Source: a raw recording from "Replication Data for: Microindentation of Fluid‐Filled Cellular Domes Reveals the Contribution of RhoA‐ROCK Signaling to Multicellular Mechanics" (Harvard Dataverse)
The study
The authors use cell monolayers that form fluid-filled domes (places where the sheet lifts off the dish) and indent them with a micro-tensiometer to test what RhoA-ROCK signalling does in multicellular mechanics. Cell type and species are not stated; a lab sheet suggests iPSC-derived choroid-plexus-like epithelium (inferred).

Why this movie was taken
It is part of a permeability assay with 4 kDa dextran, in which nine fields were each recorded twice at '0hr' and twice at '2hr' of Rho activation, with no untreated time-matched control. This is field 2, second '0hr' run, begun 12 min after the first; it is taken as baseline, but whether activator had just been added is not recorded. Live cells, top view. Grey is 488 nm-excited fluorescence, inferred to be dextran; darker areas then have less dye in the optical section. There is no cell label, domes are not annotated, and the bright specks are unidentified. One confocal plane, 4x/0.2 NA, 3.04 µm/pixel (field 3.1 mm wide); 4 frames, 78 s apart, 0 to 234 s. No stimulus is recorded during the movie; dextran and drug addition times are unknown. Contrast is fixed within the movie, with the brightest specks clipped, and cannot be compared between movies.

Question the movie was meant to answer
How is the dye distributed across the monolayer at baseline, and does this change over about 4 min?

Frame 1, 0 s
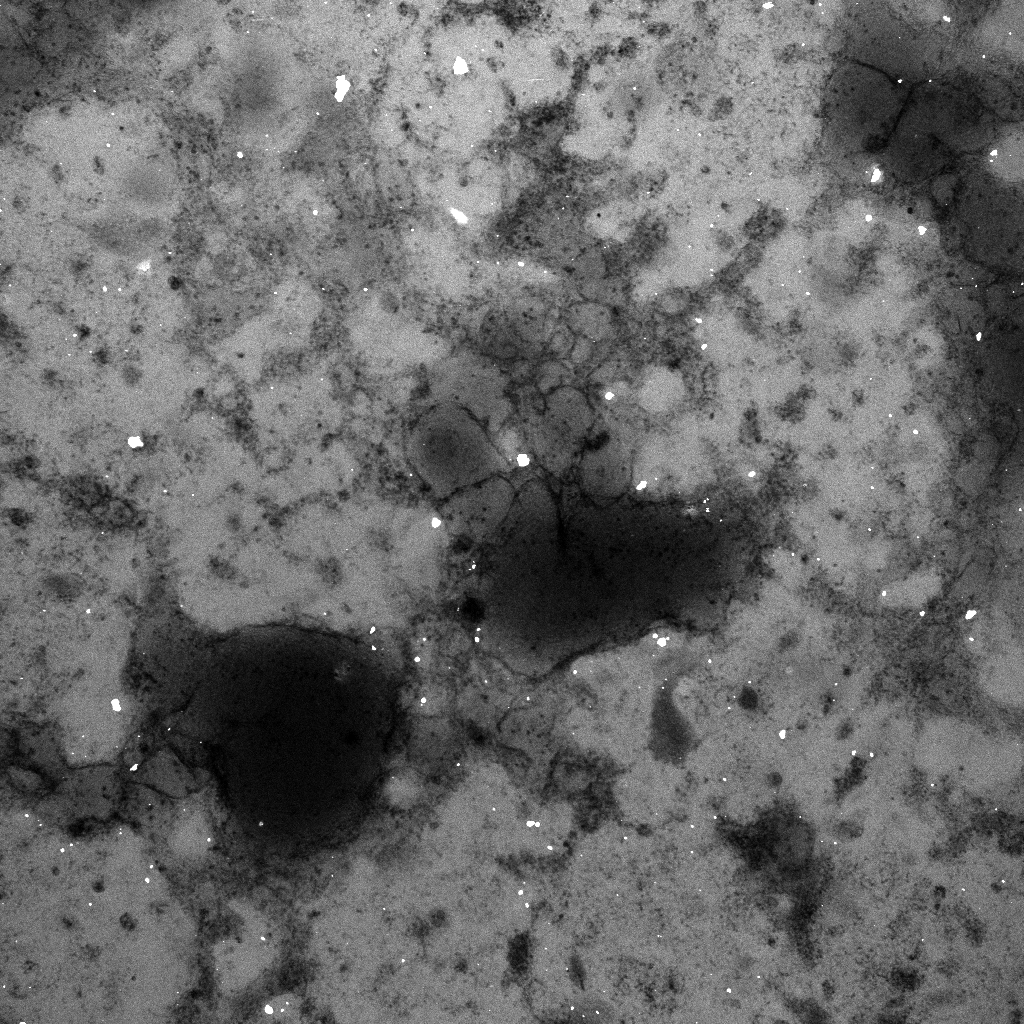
This is an epithelial sheet, possibly choroid-plexus-like. In most dome-forming cultures, cells pump ions and fluid from the apical to the basal side (PMC10690596); tight junctions limit backflow, so trapped fluid lifts poorly attached patches into domes. Native choroid plexus does the opposite, secreting apically with Na+ pumps on that face and rather leaky junctions (PMC5508927), so if this identity is right, how these domes fill is an open question. RhoA-ROCK drives actomyosin contraction, which can raise tension in the sheet; in MDCK cells its activation can also open junctions to 4 kDa dextran (PMC6141481). The assay asks whether that tracer, small enough to report paracellular leak, crosses here. It was presumably added to the medium above the cells.

At this nominal baseline, the sheet appears to keep dye out of some compartments. Two stand out, roughly 0.5 to 0.8 mm across and far larger than single cells, with dextran signal falling gradually from rim to interior. That is what fluid-filled domes with a curved, largely intact wall would give. Thin dark lines bordering them and dividing the smaller neighbouring compartments are probably folds or walls of the cell layer, which exclude dye. Several neighbours are only moderately dim, so they may be shallower, or may already hold some dextran; this thick optical section cannot separate the two. Dense tissue could also darken an area. One frame shows where dye is scarce, not how fast it enters, so barrier tightness must be judged from later frames.

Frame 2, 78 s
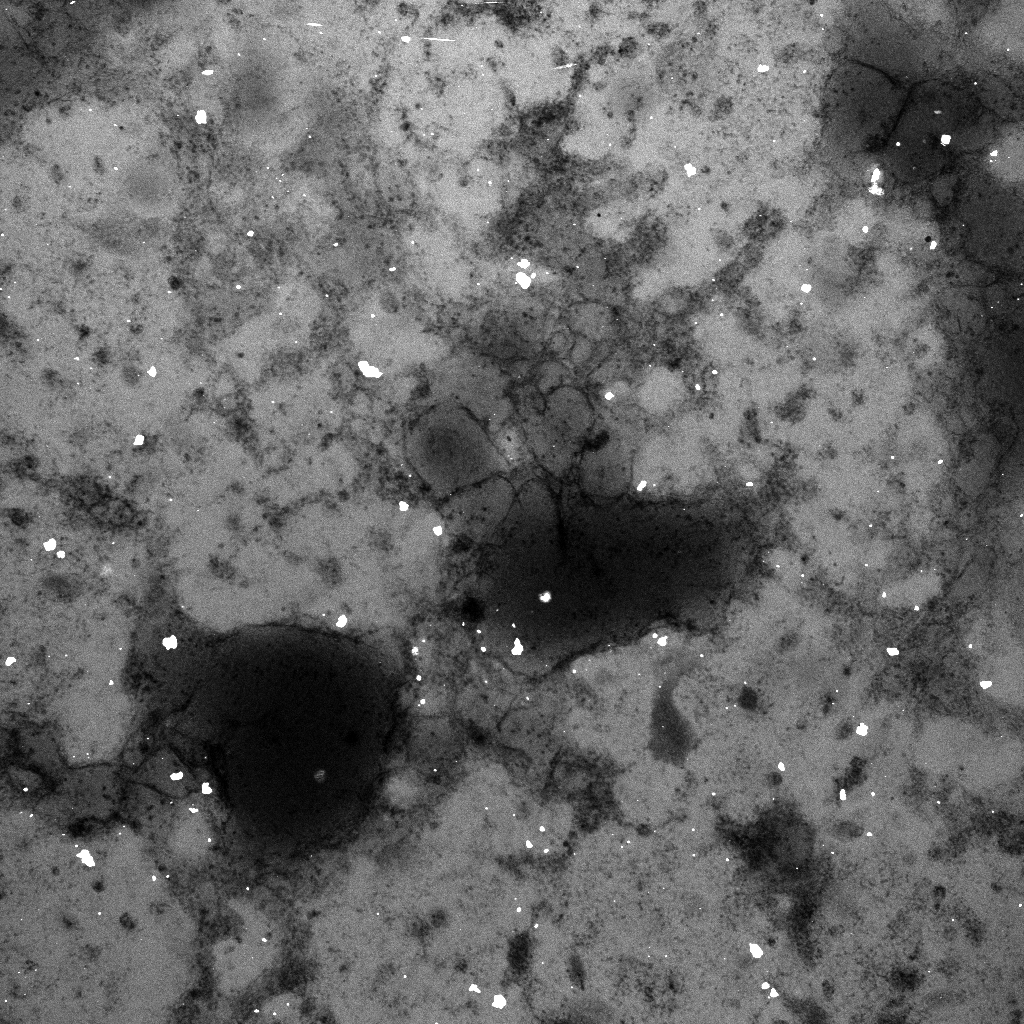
The sheet held its barrier over these 78 s, with no measurable dextran entry: the darkest interiors stay near 10% of the open-sheet signal in the compact compartment and 20% in the elongated one, with unchanged outlines and rim-to-centre shading. The steady shading is informative. Dextran of 3 to 4 kDa diffuses at about 130 to 150 µm²/s in water (PMC3821608), so dye entering open fluid through a gap at the rim should spread inward by roughly 150 µm in this time, enough to see here. A fixed gradient therefore fits a curved dome wall cutting through a thick optical section better than dye on its way in. Slow leak through tight junctions, which would brighten the whole interior, could still go unnoticed over so short a time.

The folds and smaller compartments also hold their shape, so no dome visibly collapses and the sheet shows no large contraction. What does change is the particle load: bright particles larger than about 20 µm rise from 15 to 39 across the field, and most smaller specks have changed place while a few stay put, perhaps stuck to cells. These are probably loose debris or dye aggregates moving or settling through the medium, so the dish fluid is not still, but they say nothing about permeability.

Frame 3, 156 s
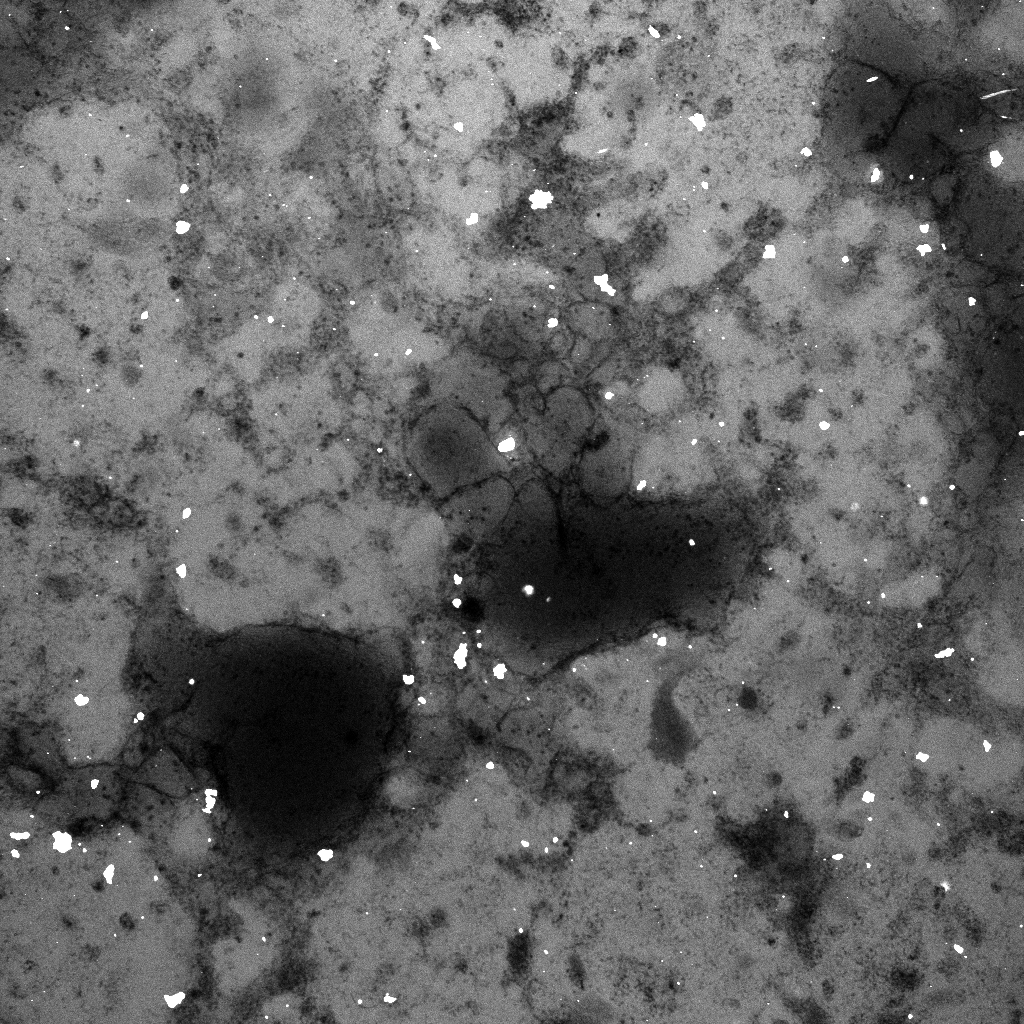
The epithelium is still holding its barrier, with no measurable dextran gain in either large dark compartment and no shift in their outlines or in the folds beside them. Since the movie began, the signal has slipped about 4% inside the compartments and over the open sheet, which fits bleaching or a light-level change, not dye moving between them. In that time dye passing through a gap at the rim would have spread about 200 µm, a large part of the way from rim to centre, so an open breach there is now less likely. If they are domes, their steady outline suggests that fluid entry and leakage roughly balance, or that both are too slow to show in under three minutes. A small leak remains possible, and dense tissue would look equally stable.

A faint, striped particle that lay over the more compact dark compartment at 78 s is gone. It left no local rise in dye and was probably moving or out of focus, so it is not evidence of entry. Large bright particles keep increasing, from 39 to 49 across the field, while the surrounding sheet shows no visible contraction.

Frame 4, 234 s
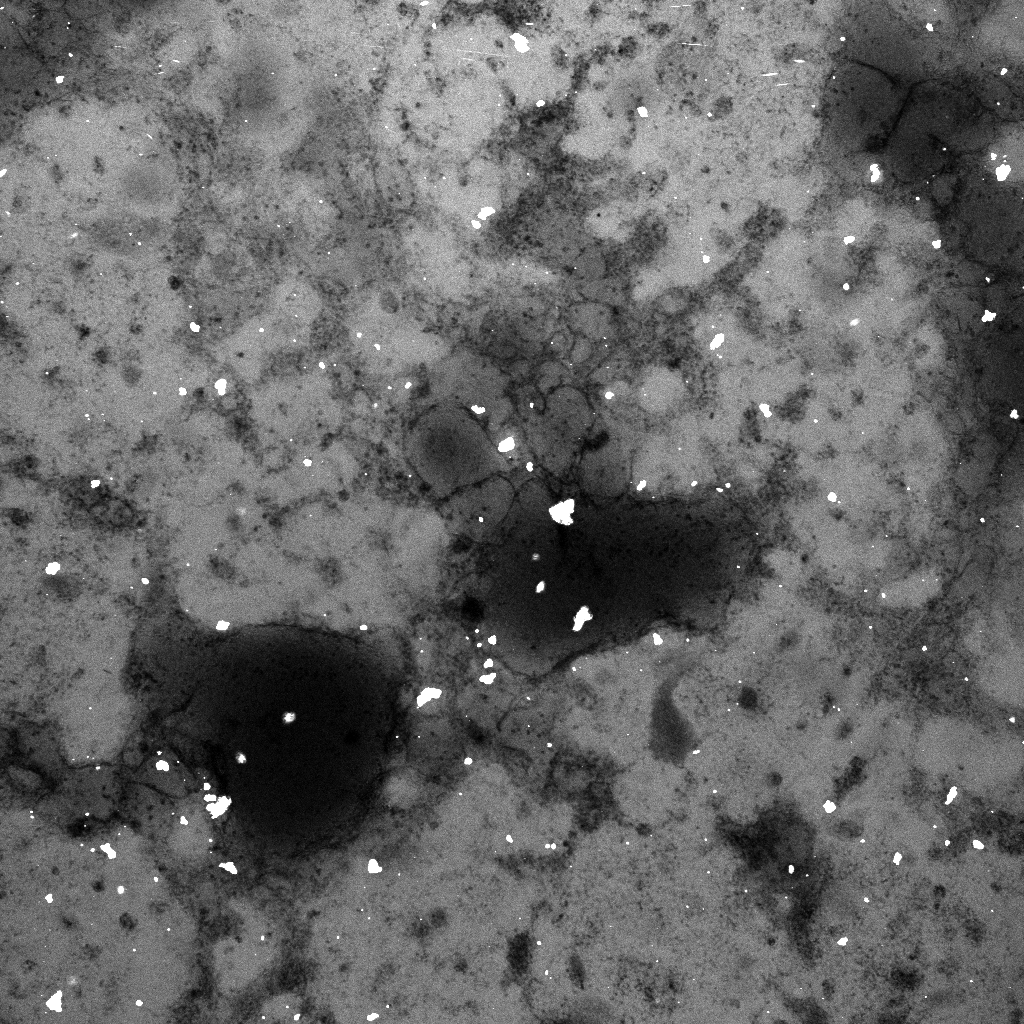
The epithelium ends the movie as it began, with dextran still scarce in both large compartments: their darkest interiors remain near 10% and 20% of the open-sheet signal, and their rims, shading and neighbouring folds are unchanged. A small darker spot inside the compact compartment, perhaps cells or debris on a dome roof, also keeps its place, so this patch is not visibly contracting sideways. Its height is not measured, but a marked swelling or sinking should have altered the outline or shading of a dome, and neither changed.

Leak through tight junctions across a dome roof would brighten the whole interior, while a breach would brighten one part of the rim first. Neither is visible. That fits an intact barrier at baseline, but 234 s is too short to exclude slow leak, and dense tissue remains possible.

More and larger bright particles now lie over both compartments, without any surrounding rise in dye, and a clump at the margin of the compact compartment has grown. The field-wide number of large particles has nearly levelled off, at 51 against 49 at 156 s. They are probably carried in the medium above, where streaks elsewhere in the field suggest particles moving during the scan. One focal plane cannot show whether a given particle is above or inside a compartment, but their arrival does not show dextran crossing the cells.

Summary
This epithelium, possibly choroid-plexus-like, appears to separate the medium from fluid beneath or within folded parts of the sheet. In most dome-forming epithelia, ion pumping draws water to the basal side and lifts the sheet (PMC10690596), tight junctions limit backflow, and RhoA-ROCK-driven actomyosin sets tension and can affect junctions. Native choroid plexus secretes toward its apical side (PMC5508927), so the filling mechanism here is uncertain. At 0 s, dextran is already unevenly distributed. It is scarcest in two compartments about 0.5 to 0.8 mm across, moderately low in smaller neighbours and along one edge of the field, and higher over most of the remaining sheet. The large compartments darken gradually inward, as curved dome walls in a thick optical section would.

At 78, 156 and 234 s the compartments keep their outlines, shading and bordering folds. The tissue shows no collapse, visible contraction or measurable dye entry. The clearest change is in the medium: bright particles larger than about 20 µm go from 15 to 39, 49 and 51. An intact barrier with balanced fluid flow is the likely reading; slow leak or dense tissue could look the same.

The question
Partly answered. The 0 s frame shows the distribution: dextran is patchy, lowest in the two large compartments, intermediate in several neighbours and highest over much of the surrounding sheet. Over about 4 min that pattern does not change: the darkest interiors stay near 10% (compact) and 20% (elongated) of the open-sheet signal, while the signal overall drifts by only about 4%. This argues against a large open breach during the recording. It does not measure permeability: dye addition time, detector background and compartment height are unknown. Baseline is also nominal, since activator may already have been present. One stable field cannot show what Rho activation does.

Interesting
First, large bright particles more than triple across the field, and a clump at the margin of the compact compartment grows. Two other second-run fields (8 and 9) show the same kind of rise, whereas two first-run fields (4 and 8) stay flat. Perhaps the medium was disturbed, or something was added, between the runs, and aggregates were still settling; that would make this a less quiet baseline. Because the rise is field-wide, preferential collection at a dome's foot is not shown. Confidence in the rise is high, in its cause low; a log of additions and particle tracking with z-stacks would test it.

Second, a dark line projects into the elongated compartment without dividing it, beside a cluster of small rounded compartments. It could be a remnant wall between merging domes, or a fold formed by compression. The structure is clear but its origin is a guess, as it does not change here. Hours-long imaging with membrane and actin labels would separate these.

Third, a few small rounded areas near the dark compartments are about as bright as open sheet. They could be leaky domes that have filled with dye, or pits open to the medium. Confidence is low; z-stacks, junction staining and photobleaching to follow dye exchange would distinguish them.

